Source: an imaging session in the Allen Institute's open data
# Nineteen dissenters: a quick seesaw among the inhibitory cells of mouse visual cortex

Seen from a distance, the inhibitory neurons in this patch of visual cortex behave as one. They rise together at certain moments of a film, sink together at others, and nearly all become more active when the mouse runs. Of all pairs among 424 cells, 89% even share some of their unprompted fluctuations, though weakly.

Nineteen cells break ranks. They are scattered over 400 µm of cortex, yet they agree with each other far better than with their neighbours, and they favour their own moments of the film. When they happen to be more active than usual for a second or two, a set of 33 cells in the upper layers tends to dip. Slower changes show no such opposition. This looks like one kind of inhibitory cell briefly holding down another, although the recording can show only the opposition and not the synapses.

A second minority keeps a slower clock. Two dozen cells, nearly all at 160 µm or deeper, stay active for tens of seconds after the mouse has stopped and the other cells have settled.

## The circuit and the experiment

Cortical inhibitory neurons come in a few large families, known from other work. Parvalbumin cells inhibit the cell bodies of excitatory neurons and closely follow local activity. Somatostatin cells inhibit dendrites, and also other inhibitory cells. VIP cells mainly inhibit somatostatin cells. Neurogliaform cells, common in layer 1 just under the brain's surface, supply a slow and diffuse inhibition. Which family is active therefore decides which part of an excitatory neuron is restrained, and for how long.

In this four-month-old female mouse, inhibitory neurons of all families made the calcium indicator jGCaMP8s. A two-photon microscope followed a 400 µm square of primary visual cortex at eight depths, from 35 to 305 µm, about 11 times a second. The top two depths lie roughly in layer 1, and the rest span layers 2 and 3 down to about the border of layer 4. Nothing in the recording marks a cell's family, so every family name attached to these cells below is a guess.

The session is a passive one within a learning study, with no task to perform. For 76 minutes the mouse watched films, its head fixed and its feet on a disc that it could turn. Fifty-five films were shown once each. In the middle of the session, one 81-second film was shown 20 times in a row. The mouse ran for a quarter of the time, in episodes separated by rests of up to 13 minutes, and it sat through 12 of the 20 showings almost without moving. The same scenes can thus be compared at rest and on the run. The pictures themselves and the pupil were not available.

"Activity" below is the percentage by which a cell's fluorescence exceeds its baseline, and changes are given in percentage points. Correlations run from +1 for identical time courses to −1 for mirror images.

## 1. Almost every cell rides a common tide

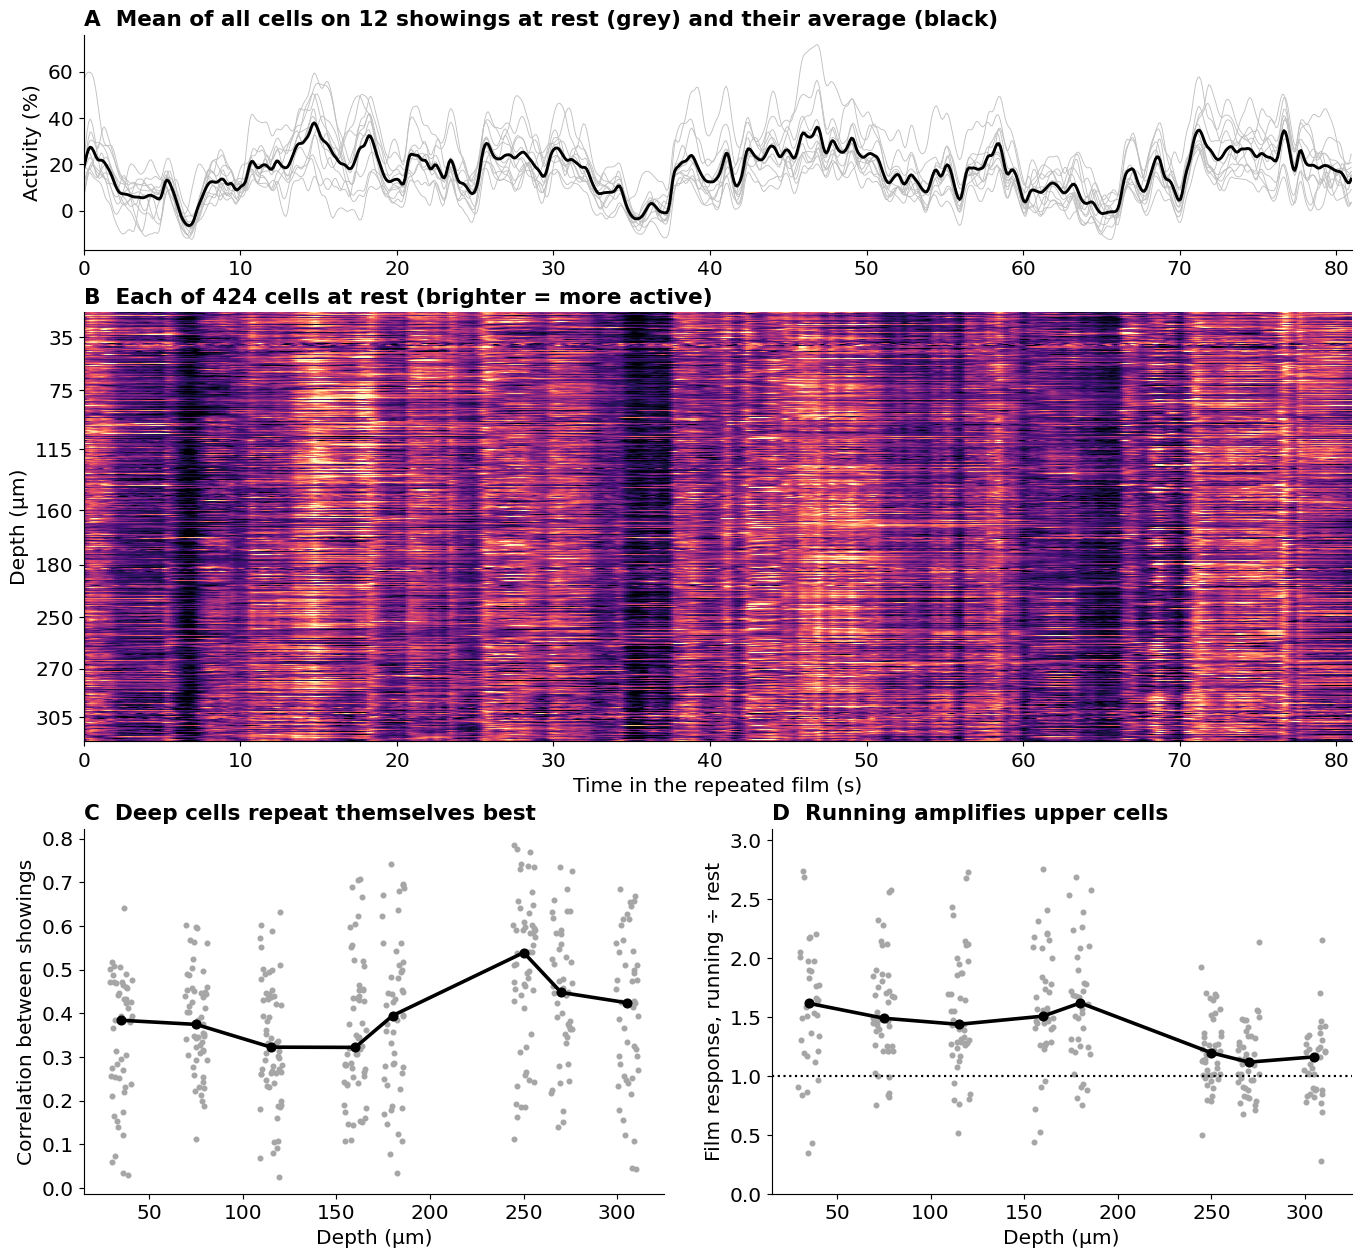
At rest, 421 of the 424 cells followed the repeated film more consistently than chance allows. The typical cell's response correlated at 0.40 between two single showings, where chance rarely exceeded 0.06. Much of the response was common to all depths (panels A and B). One shared time course carried 43% of the repeatable variation, including three troughs in which nearly the whole population went quiet. The share was the same in the brightest cells, which are least tainted by the glow of surrounding fibres.

The differences between cells were nevertheless informative. Their joint pattern identified which of the film's 81 seconds was on the screen 91% of the time, on showings set aside for the test. Their average activity alone managed 2 to 3%.

The three cells that failed to follow the film at rest were far from idle: running raised them by 83 to 150 points. This population held no sizeable reserve of cells that respond to nothing, although a wholly silent cell could have escaped detection.

The likely cause of the tide is that inhibitory cells pool input from many excitatory neighbours, and so report how strongly a scene drives the region as a whole.

## 2. Running amplifies the film in the upper 180 µm, and much less below

Running raised activity in 379 cells and lowered it in 9. That is the expected result, since all three best-studied families are known to increase their activity with running during visual stimulation (Pakan and colleagues, eLife, 2016). More particular is how the effect depended on depth (panel D above, where seven cells lie beyond the scale).

At each of the five depths from 35 to 180 µm, running enlarged a typical cell's resting pattern of response about one and a half times. At the next depths imaged, 250 to 305 µm, the factor was only 1.15. The step appeared in each of the three running episodes that fell within the repeated film. Running also lifted the overall level more in the upper cells, by a median of 39 points against 21.

The deep cells were the better witnesses to the film (panel C). Their responses correlated at 0.46 between showings, against 0.36 higher up. Fifty deep cells identified the second of the film 75% of the time, whereas fifty cells from shallower depths achieved 56 to 60%.

Movement of the brain is an unlikely explanation. Cells drifting into focus and cells drifting out of it were equally often activated by running (89% and 91%), although a shift in depth should affect them oppositely. The step also held among the brightest cells.

The step probably reflects a changing mixture of families. In a study that identified each imaged cell by its genes, in mice facing a blank screen, the families concentrated near the surface favoured running, whereas parvalbumin basket cells favoured quiet states (Bugeon and colleagues, Nature, 2022). The deep cells here had outlines about 40% larger in area, which would suit basket cells, although optical blur also grows with depth. An indicator nearing saturation in fast-firing cells could contribute to their smaller amplification.

## 3. Nineteen scattered cells share their own reading of the film

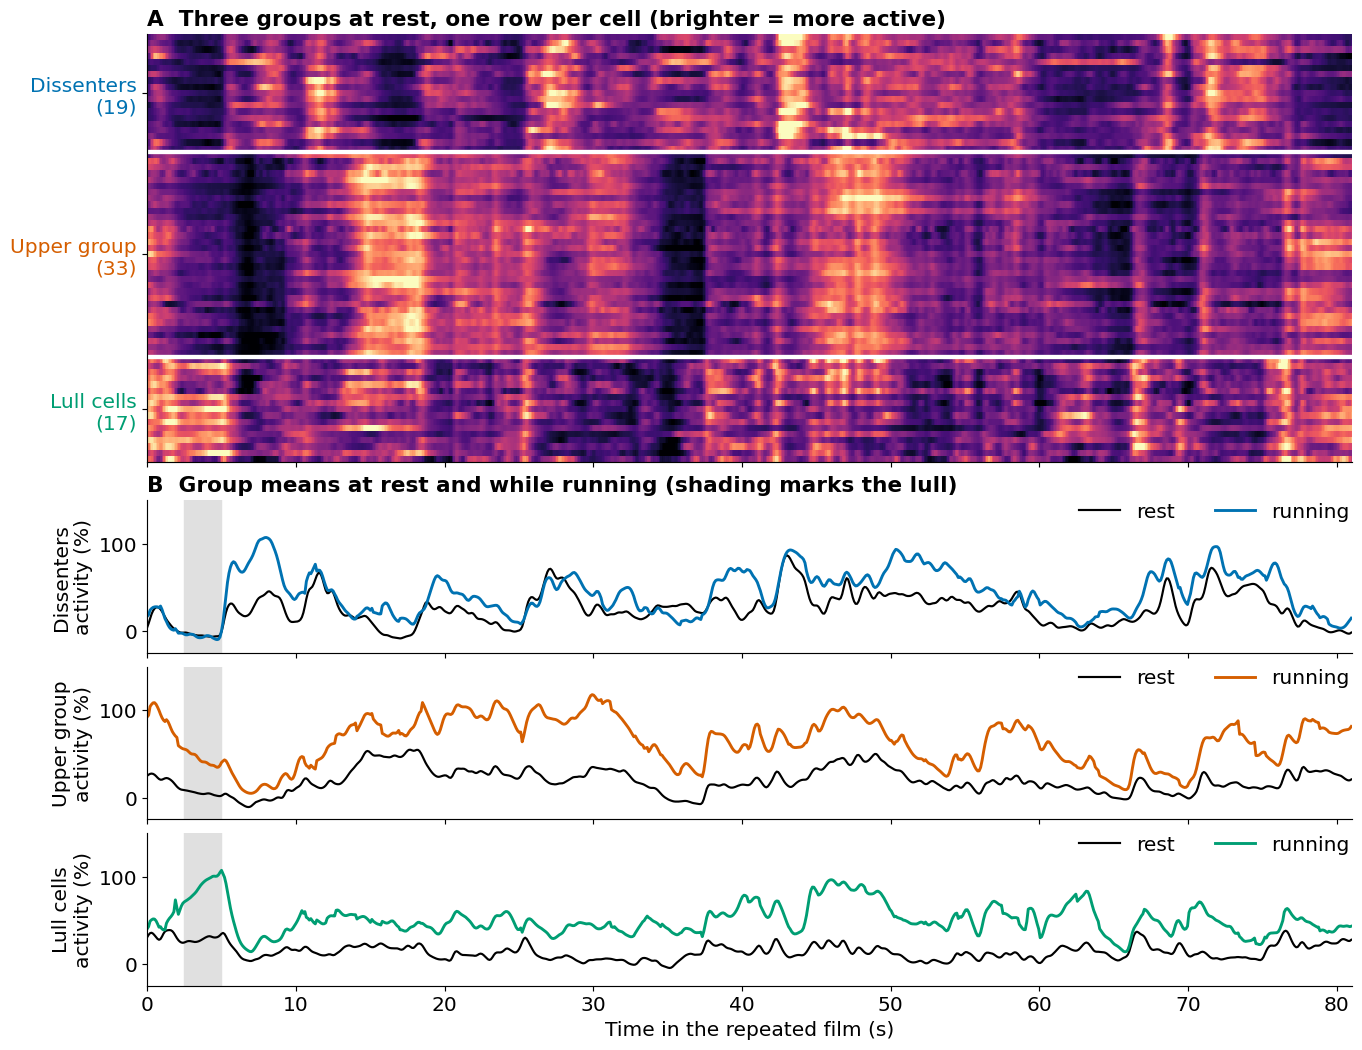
Once the common tide is set aside, some cells still rise and fall in groups. The figure shows three of about two dozen such groups, picked because they stood out. Their members were recognised from the films shown only once, so their agreement during the repeated film is a separate test.

The 19 "dissenters" lay between 115 and 270 µm deep. None was among the 105 cells in layer 1. Their film responses correlated at 0.60 with one another and at only 0.15 with other cells, whereas two ordinary cells correlated at 0.35. Distance hardly mattered. Two dissenters more than 200 µm apart still correlated at 0.59, whereas a dissenter and an ordinary cell within 50 µm of it sideways correlated at 0.16. Their agreement therefore does not come from sitting at the same spot in the map of visual space.

They were unusually dependable, with a correlation of 0.56 between showings. They peaked near 12, 28, 43 and 72 seconds, and fell quiet at 15 to 18 seconds, when most cells were near their highest. The most contrary cell of the whole session was a dissenter at 160 µm, whose film response was partly an inverted copy of the population's (correlation −0.49).

Running reshaped their response. It did not enlarge their resting pattern: the factor was 0.97, although most of them lay at depths where 1.5 was usual. Instead it favoured particular scenes. Activity at 5.5 to 9 seconds rose from 32% to 88%, while the peak near 28 seconds did not grow at all (panel B). Counting these new peaks, their film-driven swings were about 1.4 times larger on the run.

Somatostatin cells are the best guess. They are largely absent from layer 1, and they are known to prefer large, high-contrast stimuli. Cells that sum over a wide region would agree on their favourite scenes wherever they sat. Running is known to strengthen somatostatin responses to large stimuli in particular (Dipoppa and colleagues, Neuron, 2018), which could explain why only some scenes gained.

## 4. Seventeen cells come alive in a lull

Between 2.5 and 5 seconds into the repeated film, 353 of the other 407 cells fell below their average, and the dissenters sank to their floor. A group of 17 "lull cells", lying at 35 to 180 µm, did the opposite (shaded in the figure above). At rest their activity in this passage was 28%, twice their average for the film. On the four showings when the mouse ran through the passage it reached 89%, while the dissenters stayed silent. It was nearly as high once when she stepped backwards and once when she barely moved, so alertness may be enough.

VIP cells are known to behave this way towards faint patterns. They respond to low contrast during running and are suppressed by high contrast, the reverse of somatostatin cells (Millman and colleagues, eLife, 2020). The lull may therefore be a low-contrast scene, although this cannot be checked without the pictures.

The obvious mechanism would be mutual inhibition between lull cells and dissenters, and their film responses were indeed opposed (−0.39). So were their slow drifts over tens of seconds or more (−0.43). But their quick departures from the usual response were unrelated (+0.01): a chance rise in one group brought no dip in the other. The two groups may simply receive different visual input, although a drive shared by both could be masking inhibition between them.

## 5. The dissenters sit on a quick seesaw with a different group

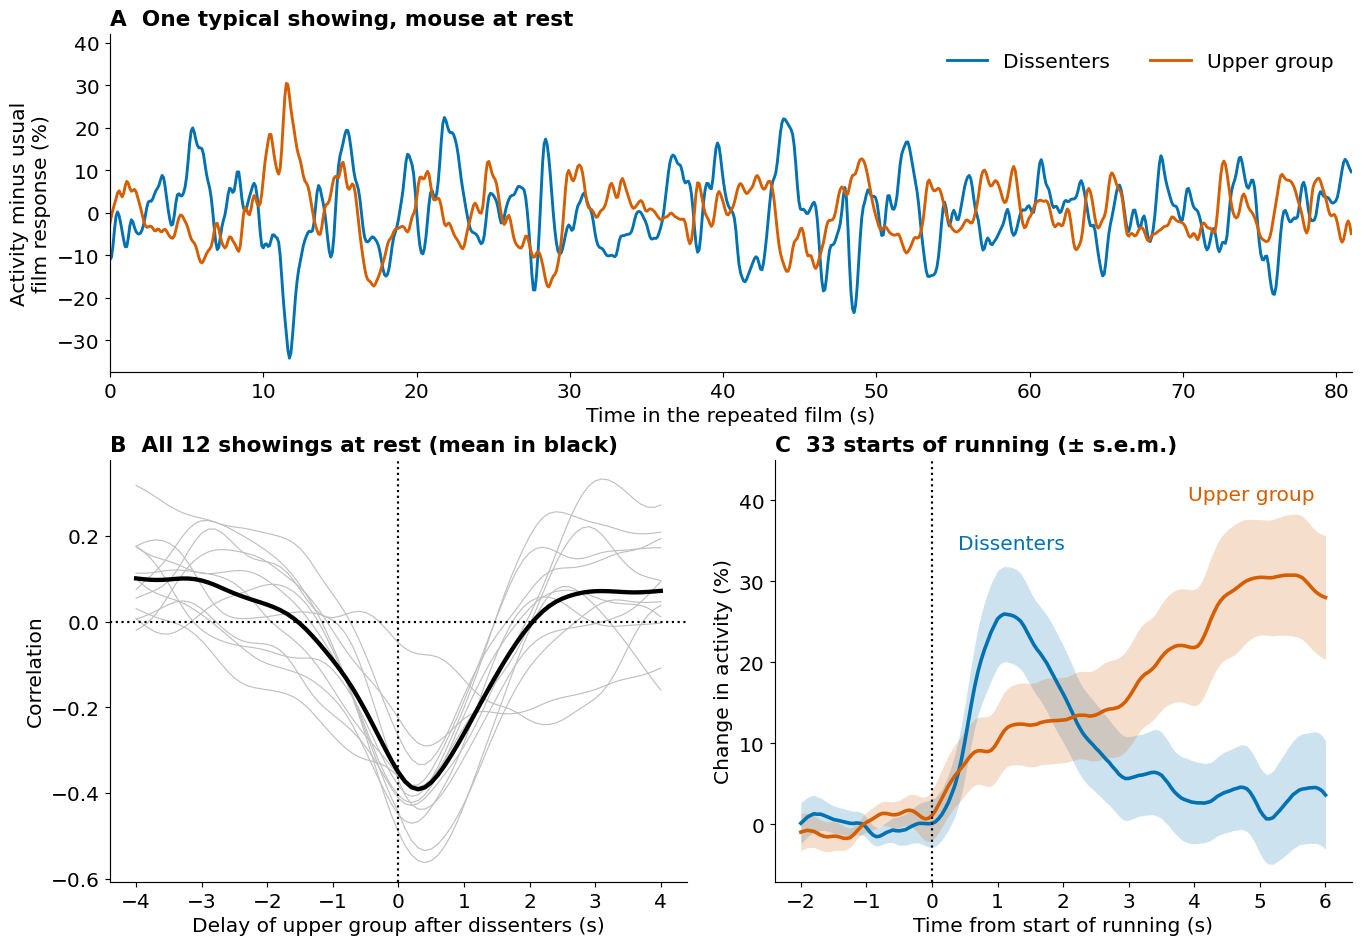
The dissenters' clearest opponents were the "upper group": 33 cells at 35 to 180 µm, 11 of them in layer 1. On average the two groups' film responses were unrelated (−0.07). The opposition emerged in what varied from one showing to the next. When the dissenters exceeded their usual response to a scene, the upper group tended to fall short of its own, in swings lasting a second or two (panel A, with slower drifts removed).

At rest these quick fluctuations correlated at −0.37. The correlation was negative in all 12 resting showings and, more weakly, in all seven showings with substantial running (−0.22). Each of the 33 upper cells took part, and about 40 other cells leaned the same way. The opposition was deepest when the upper group trailed the dissenters by 0.3 seconds (panel B).

The seesaw was only one part of these cells' activity. Their slower drifts ran, if anything, in the same direction (+0.31), and with those included the opposition all but vanished (−0.05). During the films shown once, where the response to the scene cannot be discounted, it was faint at rest (−0.12) and absent during running.

It was nevertheless specific. Other sets of 19 cells, matched to the dissenters in depth and brightness, typically correlated with the upper group at +0.34, and none of 1,000 such sets was negative. The seesaw persisted when the disc was motionless, and after allowing for signs of brain movement. Its exact strength is less certain, because all cells are overlaid by a shared glow from surrounding fibres. With that glow left in, the correlation was +0.14, against +0.59 for the matched cells. It turned negative once less than half of the estimated glow was removed.

The two groups also tended to take turns when the mouse began to run, usually after a brief pause (panel C). Across 33 starts, the dissenters rose by 23 points at around one second, but had lost most of that gain by four to six seconds, with the mouse still running. The upper group rose by 11 points at first and reached 29 points as the dissenters subsided. Changing scenes may contribute to this. In the nine or so starts where the usual film response could be discounted, the dissenters showed no dependable decline.

A known connection would fit. In auditory cortex, somatostatin cells tightly control the sensory responses of neurogliaform-like cells in layer 1 (Abs and colleagues, Neuron, 2018). If the dissenters are somatostatin cells and the upper group is largely neurogliaform, the seesaw is an alternation between two sources of inhibition onto the dendrites of excitatory neurons. That remains a guess. Two-thirds of the upper group lay below layer 1, and VIP cells, which somatostatin cells also inhibit, could be among them. A third input, such as small changes of arousal or gaze, could push the groups in opposite directions. The delay, too, could reflect slower calcium signals in the upper group and need not show who drives whom.

## 6. Two dozen cells stay on after the running ends

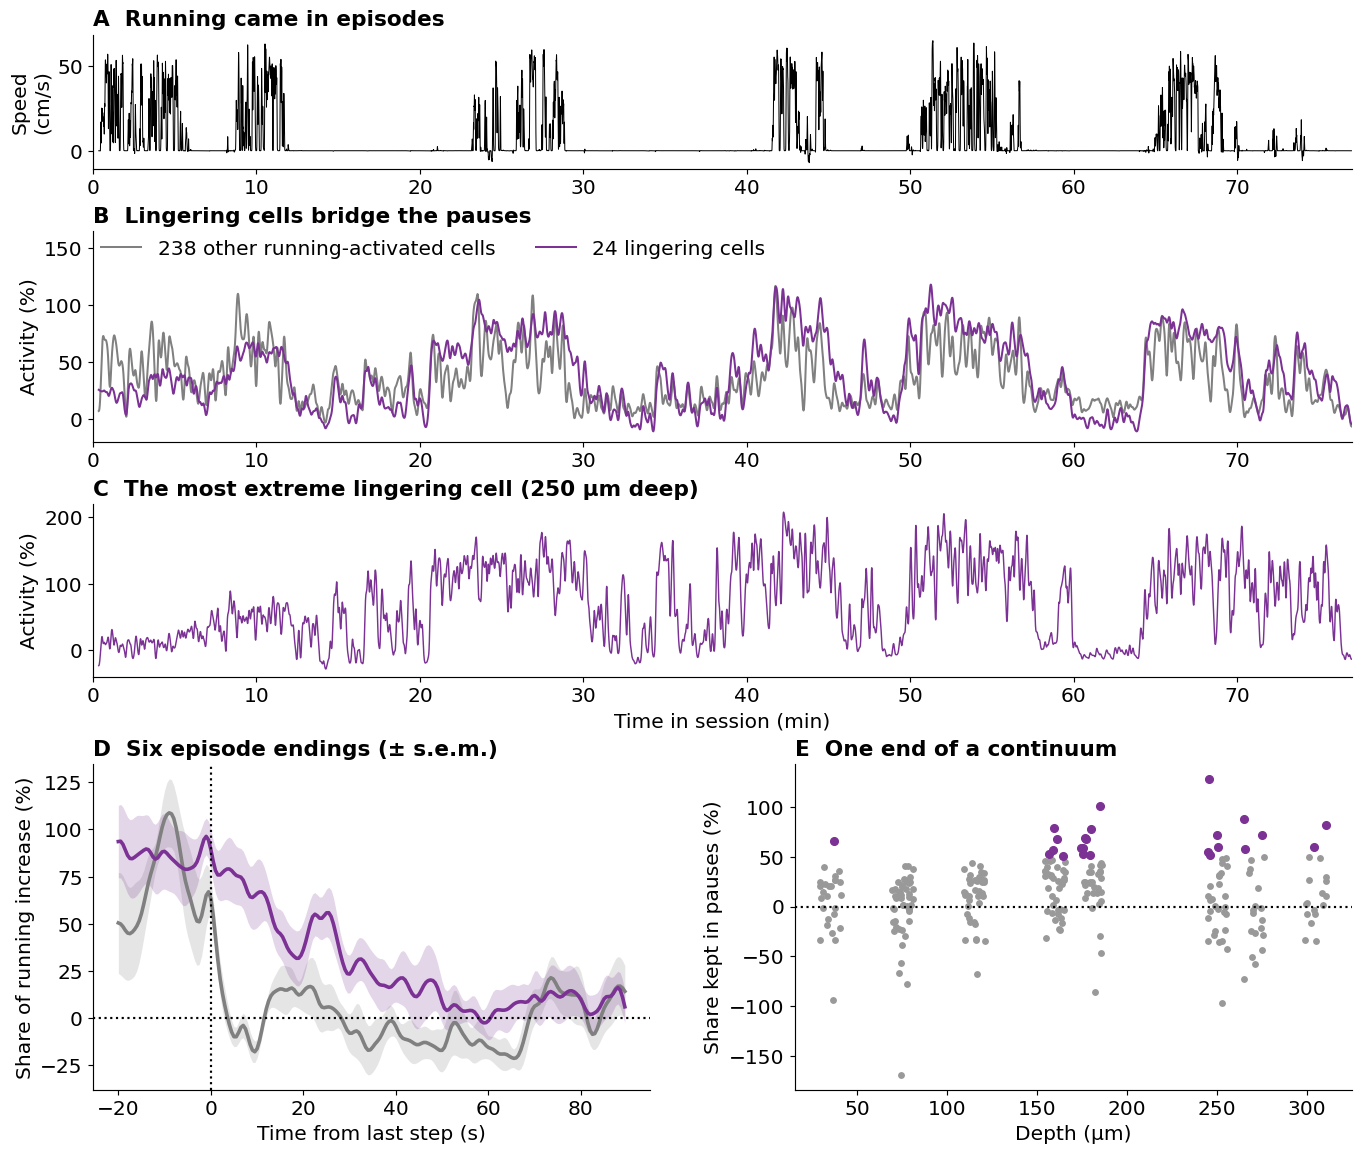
Within an episode of running, the mouse often paused for some seconds. Among the 262 cells that running raised by more than 20 points, most treated a pause almost as rest, and typically kept about a tenth of their increase. Twenty-four "lingering cells" kept more than half. They form one end of a continuum (panel E), and four of them were also dissenters. They were rare near the surface, making up 23 of 152 such cells at 160 µm or deeper and just 1 of 110 above.

The same cells outlasted the others when an episode ended for good (panel D). Over six endings, they still held 64% of their running increase 5 to 15 seconds after the last step, 43% at 15 to 30 seconds and 14% at 30 to 60 seconds. The other cells were back at their resting level within about five seconds. The difference appeared at all six endings, although it was modest at the first two. A sluggish indicator cannot explain it, because the lingering cells' brief fluctuations faded in under a second, as fast as those of cells that dropped at once.

The two most persistent cells after these endings, at 250 and 305 µm, behaved almost like switches (panel C shows one). After the opening 12 minutes, when their baseline is uncertain, each was nearly silent for 40% of the time in long rests, but for less than 1% of the time spent running. One stayed off for almost four minutes while the films played on. The two lay more than 300 µm apart, yet their slow swings during rest correlated at 0.86, against 0.36 for a typical pair of running-activated cells. They point to changes of state inside what looks, from the disc, like uniform stillness.

Acetylcholine is a plausible cause. Fibres that release it in cortex stay active throughout walking and wind down slowly afterwards, together with the pupil, whereas noradrenaline fibres fall quickly (Reimer and colleagues, Nature Communications, 2016). Cells especially sensitive to the slow signal would linger in this way. Neither transmitter was measured here.

## 7. A twitch counts for as much as a new film

When one film gave way to another, 277 cells rose significantly and only 4 fell. Averaged over 54 such changes, the population gained 8.5 points within half a second, where chance would give no more than about 2.4. The dissenters largely ignored these changes, gaining about 3 points. Rises as large as the population's occurred 17 times within the repeated film, so the cause is probably the change of picture and not its newness.

The resting mouse could produce a response of the same size by herself. During the repeated film she made 24 isolated twitches, which typically moved the disc by 3 mm. After 21 of them the population rose above its usual response to that scene. The average rise was 7.8 points, and it had mostly gone after a second and a half. A brief pulse of arousal is the likely cause, although an accompanying eye movement would also refresh the image on the retina.

Repetition, by contrast, left little trace. The population's quick responses to the film were at most about 4% smaller in the last three resting showings than in the first four, well within their ordinary scatter. The mouse ran during the very first two showings, so this comparison would miss any rapid habituation. When different films returned after 27 minutes of repetition, activity during running was 49%, against 51% just before. That transition happened only once, and she may have seen the films on earlier days. Within this session, the present scene and the state of the animal mattered much more than repetition.

## What this adds up to

In this one session, inhibition had a broad common component, which followed the film and which running amplified mainly in the upper layers. Within it were small sets of cells, each under a tenth of the population, that chose different scenes, opposed one another from second to second, or stayed active for half a minute after running. An average over all inhibitory cells would hide every one of them. The recording makes one prediction that gene labelling of this tissue could test: the 19 dissenters should prove to be mostly somatostatin cells, and their 33 opponents should not.

